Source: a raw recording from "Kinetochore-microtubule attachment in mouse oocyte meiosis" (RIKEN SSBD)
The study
The authors ask how the stability of kinetochore-microtubule attachments is regulated in space and time during meiosis I in mouse oocytes, including the roles of Aurora B/C kinase and kinetochore phosphorylation.

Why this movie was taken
It is one of several raw recordings in a set in which the Aurora B/C inhibitor AZD1152 was added 3 h after nuclear envelope breakdown. The file name includes AZD, but the set may include untreated controls, and the frame of addition is not recorded. It is one of two recordings in its session, probably consecutive parts; the stage at the first frame is unknown. Left panel: confocal fluorescence, maximum projection of 17 planes 1.5 µm apart; green is mEGFP-CENP-C (kinetochores), magenta is H2B-mCherry (chromosomes). Right panel: transmitted light, middle plane. 150 frames about 5.14 min apart, 0 to 766.5 min from the first frame; 0.119 µm per pixel, 30 µm field. Projection hides depth. Microtubules are not labelled. Images are smoothed, gamma 0.8, with fixed contrast; bleaching is uncorrected. Four frames are black. Whole-field jumps are probably re-centring.

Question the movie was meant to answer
How do the positions of kinetochores and chromosomes change over time in an oocyte from this inhibitor series?

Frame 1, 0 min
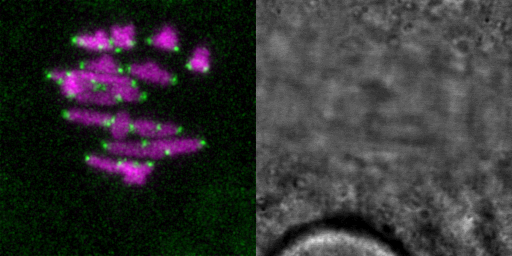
This is the chromosome set of a mouse oocyte in meiosis I. Normally it holds 20 bivalents, each a pair of homologues linked by chiasmata and sister cohesion. The two sister kinetochores of each homologue normally act as one unit, so a bivalent bi-orients when microtubules pull its homologues toward opposite poles. Aurora B/C phosphorylates outer kinetochore proteins and weakens microtubule binding, which lets wrong attachments be released; as pulling stretches the bivalent, kinetochores move away from the kinase and attachments can stabilise. Inhibiting the kinase with AZD1152 tests whether attachments then persist, right or wrong, although this oocyte's treatment is uncertain.

The bivalents are already condensed and many seem to be under tension. H2B marks elongated bodies lying nearly parallel, with CENP-C foci at many of their ends, as expected if homologues are being pulled along a shared spindle axis running along their length. Microtubules are unlabelled, so that axis is inferred, though the granule-poor cytoplasm around the chromosomes fits a spindle. Alignment is incomplete: bivalents are staggered along the axis, and a few compact ones sit at the edge, perhaps less stretched or seen end-on. This suggests prometaphase or early metaphase I, with no homologue separation evident, although overlap in projection prevents pairing every kinetochore.

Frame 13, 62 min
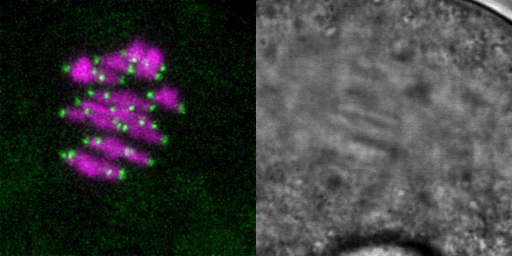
The bivalents gather closer to the spindle equator while staying bi-oriented, so this looks like progressing congression in late prometaphase. For the first half hour they remain spread over roughly 19 µm along the inferred axis, with some lying end to end. Between about 31 and 51 min the spread shrinks to about 14 µm, then holds. Many bivalents keep CENP-C foci at opposite ends of similarly elongated bodies, so alignment comes from moving whole bivalents rather than relaxing their stretch. Their changing order and offsets suggest kinetochore fibres that still grow and shrink, probably helped by motors pushing on the arms; this alone does not reveal whether Aurora B/C is active.

A plate is not yet tight, as several bivalents remain offset. Some compact ones also carry foci on opposite sides along the axis, which argues against the earlier end-on reading for these; their arms or chiasma positions may differ instead. No homologue separation is evident.

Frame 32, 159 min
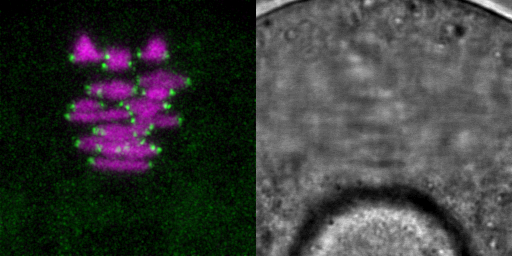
The bivalents lose and then regain their loose alignment, so the congression suggested at 62 min was not steady progress. Their spread along the inferred spindle axis grows from about 14 µm to about 21 µm by 93 min, when several sit well off the equator. It stays wide at 113 min, then shrinks back to about 14 µm by 144 min and holds. Displaced bivalents still carry CENP-C foci at opposite ends, so they probably keep pole-to-pole attachments while the forces on the two sides become unequal. One wedge-shaped bivalent keeps its kinetochores about 4 µm apart at 93, 108 and 144 min, so spindle tilt explains little of this, although a change in spindle length could contribute.

Some outlying bivalents are wedge-shaped, with kinetochores at the base corners and chromatin pointing away from the spindle. This suggests that their arms bulge outward, explaining their compact look better than low tension does.

No tight plate has formed and no homologue separation is evident. Impaired alignment under AZD1152 would fit, but so would slow prometaphase in an untreated oocyte.

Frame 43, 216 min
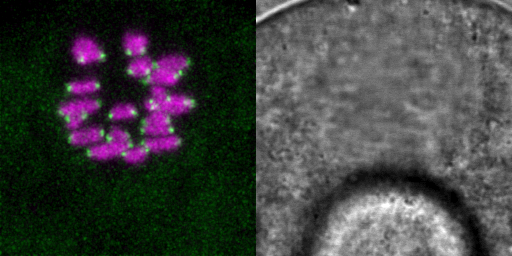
The bivalents lose alignment again, and then the spindle probably starts tilting out of the plane of view. Between 159 and about 201 min their spread along the inferred spindle axis widens from about 14 to 19–20 µm. Bivalents keep most of their stretch meanwhile: the kinetochores of one wedge-shaped bivalent stay about 3.6–3.9 µm apart until 195 min, so whole bivalents have shifted along the axis. This is not homologue separation, because many chromosomes on either side still carry CENP-C foci at opposite ends.

After about 200 min nearly all bodies shorten together. The wedge's kinetochores go from 3.6 µm apart at 195 min to 2.4 µm now, and those of a slender bivalent on the left flank from about 4.8 µm at 206 min to 3.4 µm. The bivalents now flank a largely empty centre. Shared foreshortening of stretched and compact bivalents alike favours tilt, which would also reveal a peripheral ring of chromosomes around the spindle core. Weaker pulling on homologues could add to it but need not be invoked. The inhibitor's role remains unresolved.

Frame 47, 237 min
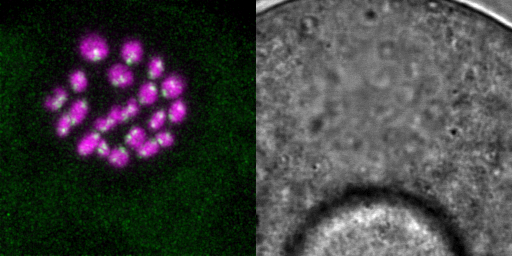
The whole spindle probably turns until its axis points largely along the line of view, so the bivalents are now seen nearly end-on. Over these 20 minutes almost all of them swing together and appear shorter, while the two CENP-C foci of each draw together. In the uppermost bivalent these foci go from about 2.5 µm apart to nearly superimposed. Roughly 20 separate H2B bodies can now be distinguished, many still with paired foci, as expected for intact bivalents rather than separated homologues.

Seen this way, the chromosomes line much of the spindle's periphery, with others crossing its interior. The uppermost ones keep kinetochores on the inward side and chromatin outward, supporting the bulging-arm reading.

This completes the shared shortening under way since about 200 min and shows that it came largely from tilt. The present 16 µm width reflects mainly spindle breadth, so alignment, stretch and any inhibitor effect cannot be judged from this view.

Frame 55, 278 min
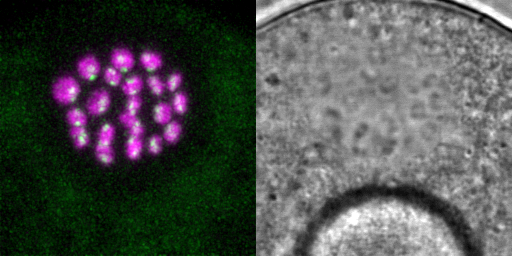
The spindle probably now turns about its own long axis, still lying largely along the line of view, and the bivalents travel with it. Between about 242 and 262 min the large bivalent at the top of the group swings about 50° counterclockwise to its left flank, while the row of small bivalents through the middle swings from oblique to nearly upright. Neighbours mostly keep their relative places, so this looks like shared rotation rather than exchange of positions. The oocyte's edge gives no sign of turning, but a rolling cell cannot be excluded.

After 262 min this turning largely stops, yet many CENP-C pairs change from roughly sideways to nearly upright, which suggests that the spindle axis is wobbling.

The bivalents remain intact, about 20 bodies, many with paired foci, and spindle breadth stays near 14–16 µm. The large peripheral ones still point kinetochores inward and chromatin outward, so that arrangement persists. Homologues show no sign of separating, though this view hides movement toward the poles.

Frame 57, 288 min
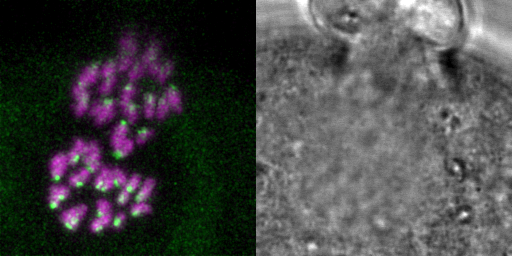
The oocyte enters anaphase I. At 278 min about 20 intact bivalents were visible; five minutes later roughly twice as many smaller H2B bodies fill the same end-on outline, so most homologues have probably come apart. By 288 min two chromosome sets lie about 13 µm apart. In the set deeper in the oocyte, many CENP-C foci lead on the outward side with arms trailing, as expected of kinetochores pulled poleward; the outer set is dimmer and less clear. The cortex beside it bulges between two dark shoulders, fitting first polar body extrusion.

Known upstream steps are APC/C activation and separase cleaving arm cohesin. Separation is incomplete: a body between the sets carries foci at opposite ends, nearly 4 µm apart, so it may be an unresolved bivalent, and a smaller chromosome lags beside it. Incorrect attachments could explain both, but early anaphase lag could too. The spindle's apparent swing into view and the field jump prevent a reliable separation speed.

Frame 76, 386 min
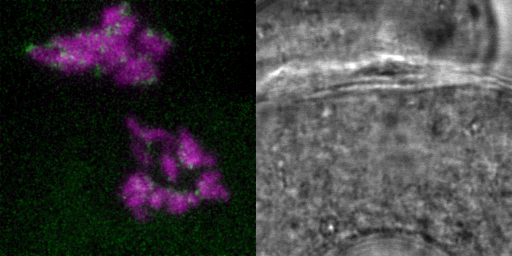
The oocyte finishes meiosis I, passes through a short interkinesis-like pause and starts organising meiosis II. The body with foci at both ends between the sets is gone at 293 min. One chromosome then trails the retained set with CENP-C facing it, and joins by 298 min, so the laggards look resolved, though a bivalent drawn whole to one side cannot be excluded.

By 304 min the retained chromosomes pack into a mass about 10 µm wide, with most clear foci on the side leading into the cytoplasm. CENP-C also spreads over the whole mass: between about 309 and 340 min its typical level there is some three times that at 283 min, while H2B gains only about a quarter. Falling CDK1 activity could let free CENP-C bind chromatin. This haze largely drops between 345 and 355 min as the mass opens into an arc, probably as CDK1 rises again. Other mouse oocytes individualise their chromosomes about 80 min after anaphase onset, following a brief interkinesis (PMC6680117).

The chromosomes form a ring by about 376 min, roughly 12 µm across at 386 min, with many kinetochores inward and arms outward, probably around an assembling spindle. A small body seen apart from 355 min joins it.

The partner set leaves view after 298 min and returns from 365 min. A membrane boundary by 370 min supports polar body formation; this set then loosens too.

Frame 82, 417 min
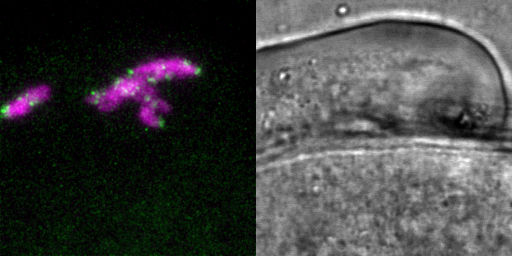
The first polar body keeps its chromosomes condensed in separate clumps, rather than rebuilding an interphase nucleus. Its rounded outer contour and the boundary with the oocyte are now both in view, with the chromosomes inside that lobe, which strengthens the polar body reading. From 396 min one clump is separate from the main group, though the shifting imaged volume may have brought it in.

Between 396 and 406 min the main mass narrows into a curved bar about 13 µm long with a side branch. It then barely changes through 417 min, with CENP-C foci along its edges and tips. The imaged volume moves during the narrowing, so sampling may explain much of it. Residual microtubules or a small spindle could also have ordered it this way, as could compaction, flattening in the lobe or a turn to edge-on view.

The oocyte's own set is last seen as a clump at 391 min and then leaves the imaged volume, with only a fragment at 396–401 min, so its meiosis II progress and any inhibitor effect cannot be followed here.

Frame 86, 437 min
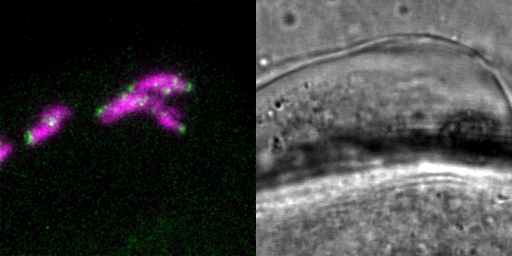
The first polar body's chromosomes stay condensed and rearrange only slightly, so there is still no sign of an interphase nucleus forming. The main mass shortens by about 1–2 µm and resolves into two overlapping rods and a side branch. Between 422 and 437 min the forked branch becomes a straighter rod, with CENP-C at its free tip. Kinetochores at several other tips could mean that residual microtubules still pull on them, but a small turn or continued compaction would look similar.

The neighbouring clump becomes more lobed and its gap to the main mass narrows from about 4 to 3 µm. A third piece beyond it comes in with the field shift, so it does not show new fragmentation. The set therefore lies scattered along more than 20 µm of a lobe nearly as wide as the field or wider. That seems large for a first polar body and may reflect less asymmetric cytokinesis, or flattening.

A dark-rimmed round body near the oocyte boundary contains granules and largely lacks H2B, so it is probably a cluster of organelles or vesicles, not a nucleus.

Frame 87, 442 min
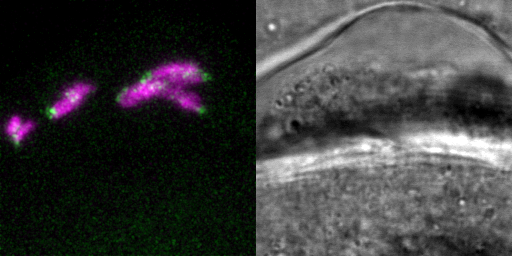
The first polar body's chromosomes travel almost as a unit, so this five-minute step shows little active rearrangement. The main mass and the neighbouring clump shift about 3–4 µm along with the oocyte boundary, as expected from a field shift, while the gap between them stays near 3 µm. CENP-C stays at the same tips, and H2B still shows condensed bodies rather than a nucleus.

The third piece is now fully visible as a small lobed body with CENP-C at one tip and near its middle, so it probably carries at least one chromosome. The set spans about 25 µm.

The chromosomes overlie granular cytoplasm beneath a smooth, organelle-free cap, which now looks about 2 µm taller. A bleb could explain this, but the blurred round inclusion suggests a changed focal plane. The outer contour is most likely the polar body's own edge, because it curved down to meet the oocyte boundary at 396–417 min.

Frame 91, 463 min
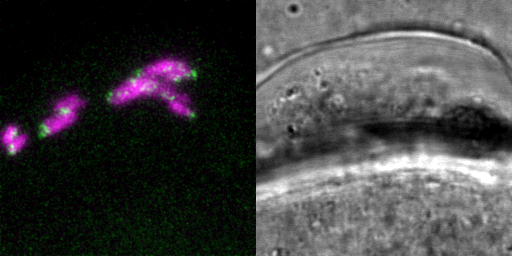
The first polar body keeps its chromosomes condensed and carries them along largely passively, with no sign of a nucleus re-forming. The set tilts with the lobe by 448 min. The main bar then swings back by 453 min, while the two outer pieces stay about 2 µm lower relative to it. After that little changes: the gap from bar to neighbour narrows only slightly, from about 2.9 to 2.6 µm, so any pulling together is very slow. The side branch opens only slightly, so microtubule pulling need not be invoked.

The neighbouring clump now looks like two bodies overlapping end to end, with CENP-C both at its outer tip and near their junction, so it probably contains at least two chromosomes. The smallest piece keeps foci at two sites, from either two chromosomes or two sister kinetochores seen apart.

The tall clear cap flattens into a broad dome as the round inclusion sharpens, favouring a change of focal plane, though a retracting bleb remains possible.

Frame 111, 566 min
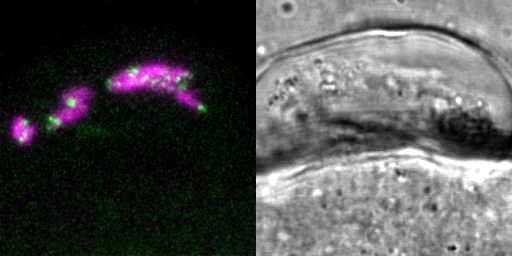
The first polar body's chromosomes stay condensed for another 100 minutes and slowly pack or turn within a nearly fixed layout. H2B shows no rounded, decondensing mass, so there is still no sign of a nucleus re-forming. The overlapping rods of the main mass become one smooth arched bar, mostly between about 499 and 530 min, and the side branch narrows. Its CENP-C focus stays at the tip, which residual microtubules could explain, but rotation toward edge-on or chromosomes sticking together fits as well.

The three chromosome groups keep their order and a total span of about 23 µm, although the gap between the bar and its neighbour shrinks from about 2.6 to 1.7 µm by 540 min. Part of that narrowing comes from the bar lengthening by about 1 µm. The neighbouring clump keeps CENP-C at its tip and middle. The smallest piece stays two-lobed until 550 min and then looks rounder, perhaps from turning. Strong spindle forces therefore seem unlikely.

A faint haze in the CENP-C channel near the neighbouring clump, clear by 550 min, lacks H2B, so it is probably unbound protein or autofluorescence. The dark inclusion still looks granular, supporting an organelle cluster.

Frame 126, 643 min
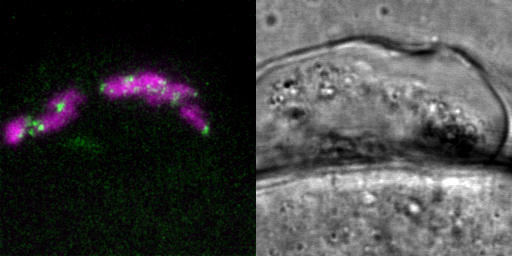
The first polar body's chromosomes remain condensed and close together at one end, while its surface begins to buckle. The smallest piece and the neighbouring clump were separated by over 1 µm; mainly between 617 and 643 min they come into contact, with CENP-C foci gathering at the junction and H2B mostly on either side. Residual microtubules could draw kinetochores together, but turning or chromosome stickiness would look similar. The gap to the main bar does not close, so the whole set is not contracting. The side branch angles more steeply while keeping CENP-C at its tip.

The outer contour flattens by about 602 min and is clearly indented by 622 min, perhaps through local cortical contraction, changed internal pressure or early deterioration. This surface buckles and curves down to meet the oocyte boundary, again as expected of the polar body's own edge. The dark inclusion resolves into granules and small vesicle-like bodies, supporting an organelle cluster, although focus may contribute.

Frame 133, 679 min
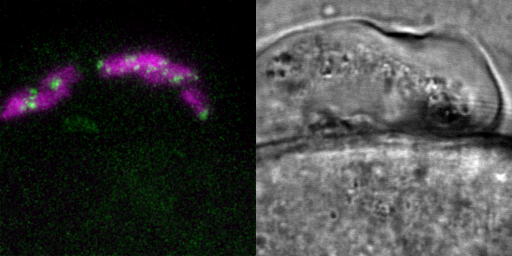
The first polar body's chromosomes stay condensed and continue to pack locally, with no sign of a nucleus re-forming. The smallest piece and the neighbouring clump met by 643 min; by about 669 min H2B forms one nearly continuous rod across their junction, and the CENP-C foci there bunch more tightly. The whole set still spans about 24 µm and the gap to the main bar widens slightly, from about 2 to nearly 3 µm, so no force is gathering all the chromosomes. Chromosome stickiness, a slight turn that makes the pieces overlap in projection, or a local pull by residual microtubules could explain the joining. The side branch keeps CENP-C at its tip.

The surface dent persists but does not clearly deepen, which argues against rapid collapse; its sharper look at 679 min comes with a focus change. The H2B-free haze now overlies a granular patch at the polar body's base, so autofluorescent organelles or debris become likelier than freely diffusing CENP-C, although the two views sample different depths.

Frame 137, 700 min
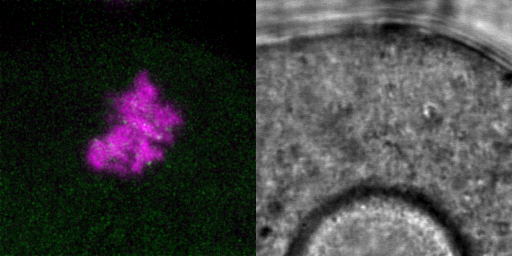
The oocyte's own meiosis II chromosomes are probably back in view, still condensed after about 300 min out of sight. At 694 min H2B marks a few clumps inside the oocyte; by 700 min they form a ragged mass roughly 13 µm long with protruding arms, about 5 µm beneath its boundary at the nearest point. So rapid an expansion reflects the shifting imaged volume, not chromosomes gathering. The absence of a rounded nucleus fits the oocyte remaining in M phase, as normal metaphase II arrest would predict, but arrest itself cannot be confirmed.

The open ring of 386 min has become a filled mass, perhaps a plate seen tilted or a poorly aligned set. CENP-C foci are few and faint, perhaps because of depth, so orientation and attachment cannot be judged.

The polar body's chromosomes leave view without obvious rearrangement, and the haze travels with them, favouring a fixed structure. The large round body deeper in the oocyte, present beside the chromosomes since the start, lacks H2B, so it is probably an oil droplet left by microinjection.

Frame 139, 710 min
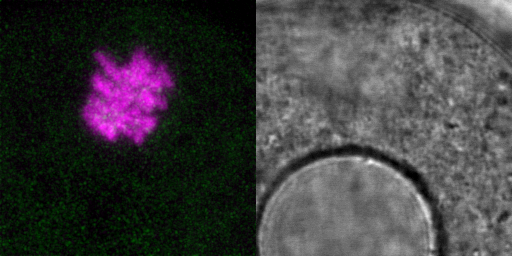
The oocyte's meiosis II chromosomes now resemble a plate seen roughly face-on, a clearer reading than at 700 min. H2B changes from an oblique, lobed mass to a filled, nearly round one about 10–12 µm across, with short arms projecting around much of its rim. Most of the change comes by 705 min, and the outline then holds. A metaphase II plate viewed along its spindle axis would look like this, with arms splayed outward, but a compact, unaligned cluster could too. The imaged volume moves deeper in the same step, so the ragged shape at 700 min was probably partly incomplete sampling, and chromosome movement is not needed to explain the rounding.

A granule-poor patch overlapping the chromosomes could be the spindle region, though weak focus is possible. No sister separation or nucleus is evident. Scattered, faint CENP-C signal still prevents judging attachment or any inhibitor effect.

The round inclusion sharpens into a homogeneous, smooth-rimmed sphere about 21 µm wide, supporting an injected oil droplet.

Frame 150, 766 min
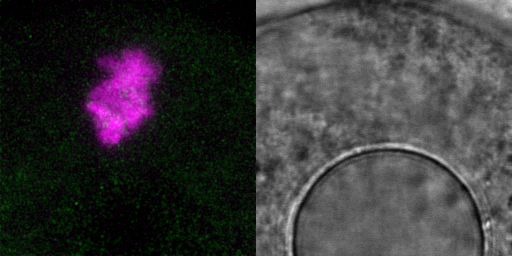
The oocyte probably remains in meiosis II as the recording ends: its chromosomes stay condensed in one group, with no nucleus and no sustained separation into two sets. By 720–730 min H2B narrows from a nearly round mass to an oblong about 12 by 8 µm. Its long axis then turns by about 30° from oblique toward upright between about 725 and 766 min. Both changes fit a plate tilting away from face-on and turning, which supports the plate reading at 710 min. The droplet shifts about 5 µm relative to the chromosomes, so rolling of the oocyte may contribute, although spindle movement or rearrangement within a loose cluster remains possible.

The plate, if it is one, is not tight. At 756 min a body about 2 µm long protrudes almost free of its side, then rejoins the outline by 766 min. A chromosome could have moved briefly off the plate, but turning could also expose one. CENP-C remains too faint to show attachments, so any inhibitor effect stays unresolved.

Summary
Spindle microtubules pull the homologues of each bivalent toward opposite poles while cohesion holds them together; releasing arm cohesion then lets them part. Aurora B/C normally destabilises faulty attachments. At 0 min this oocyte was in meiosis I, with stretched, intact bivalents and CENP-C at many opposite ends. Their spread along the inferred spindle axis fell from about 19 to 14 µm by 51 min, widened to 21 µm by 93 min, narrowed by 144 min and widened again by about 200 min, without a tight plate. The spindle then probably tilted, lying nearly end-on by 237 min and revealing about 20 bivalents, many lining its periphery. Anaphase I began near 283 min. The retained chromosomes packed together, with CENP-C spread over them, through an interkinesis-like pause, then opened from about 350 min into a ring, probably entering meiosis II. From about 396 to 689 min the view centred on the first polar body, whose chromosomes also stayed condensed. The oocyte's set returned by 700 min as a possible loose plate and remained one group at 766 min.

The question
The movie answers this partly. Up to about 195 min, bivalents repeatedly approached and left the equator while many kept kinetochores at opposite ends and most of their stretch, so positions fluctuated without obvious loss of bi-orientation. From about 200 to 278 min, shared movements mainly reflect spindle turning, which hides alignment. At 278–288 min homologues separated into sets about 13 µm apart, with one possible unresolved bivalent lagging; nothing remained visible between the sets by 298 min. Later, the oocyte's kinetochores were mostly out of view or too faint. A companion oocyte kept clear CENP-C foci on its later plate, so signal loss with depth is likelier here than a general loss of CENP-C. That companion divided much like this one, whereas another apparently failed to divide and kept its chromosomes scattered. Because the treatment of each is unknown and microtubules are unlabelled, the movie cannot tell whether Aurora B/C inhibition affected alignment or attachment.

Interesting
First, large bivalents sit around the spindle with kinetochores inward and arms outward (237–278 min). Their arms may be pushed out or excluded by dense microtubules. I am fairly sure of the arrangement, not the cause. Imaging labelled microtubules in three dimensions, with and without chromokinesin depletion, would test this.

Second, CENP-C spreads over all the retained chromatin after anaphase (about 309–340 min), some threefold above its level at 283 min while H2B gains about a quarter, then falls sharply between 345 and 355 min as the chromosomes open out. The companion oocyte that divided shows the same surge. A dip in CDK1 activity may let spare CENP-C bind chromatin during interkinesis; the rise is clear, its cause is a guess, and tight packing may add to it. A CDK1 sensor, photobleaching recovery and non-degradable cyclin B would test this.

Third, polar body chromosomes stay condensed for over five hours, and CENP-C foci bunch where two pieces meet (617–669 min). Persistent CDK1 activity and residual microtubules could explain these respectively. The condensation is clear; the bunching could be turning or stickiness. A CDK1 activity sensor, tubulin imaging and brief nocodazole treatment would separate these.

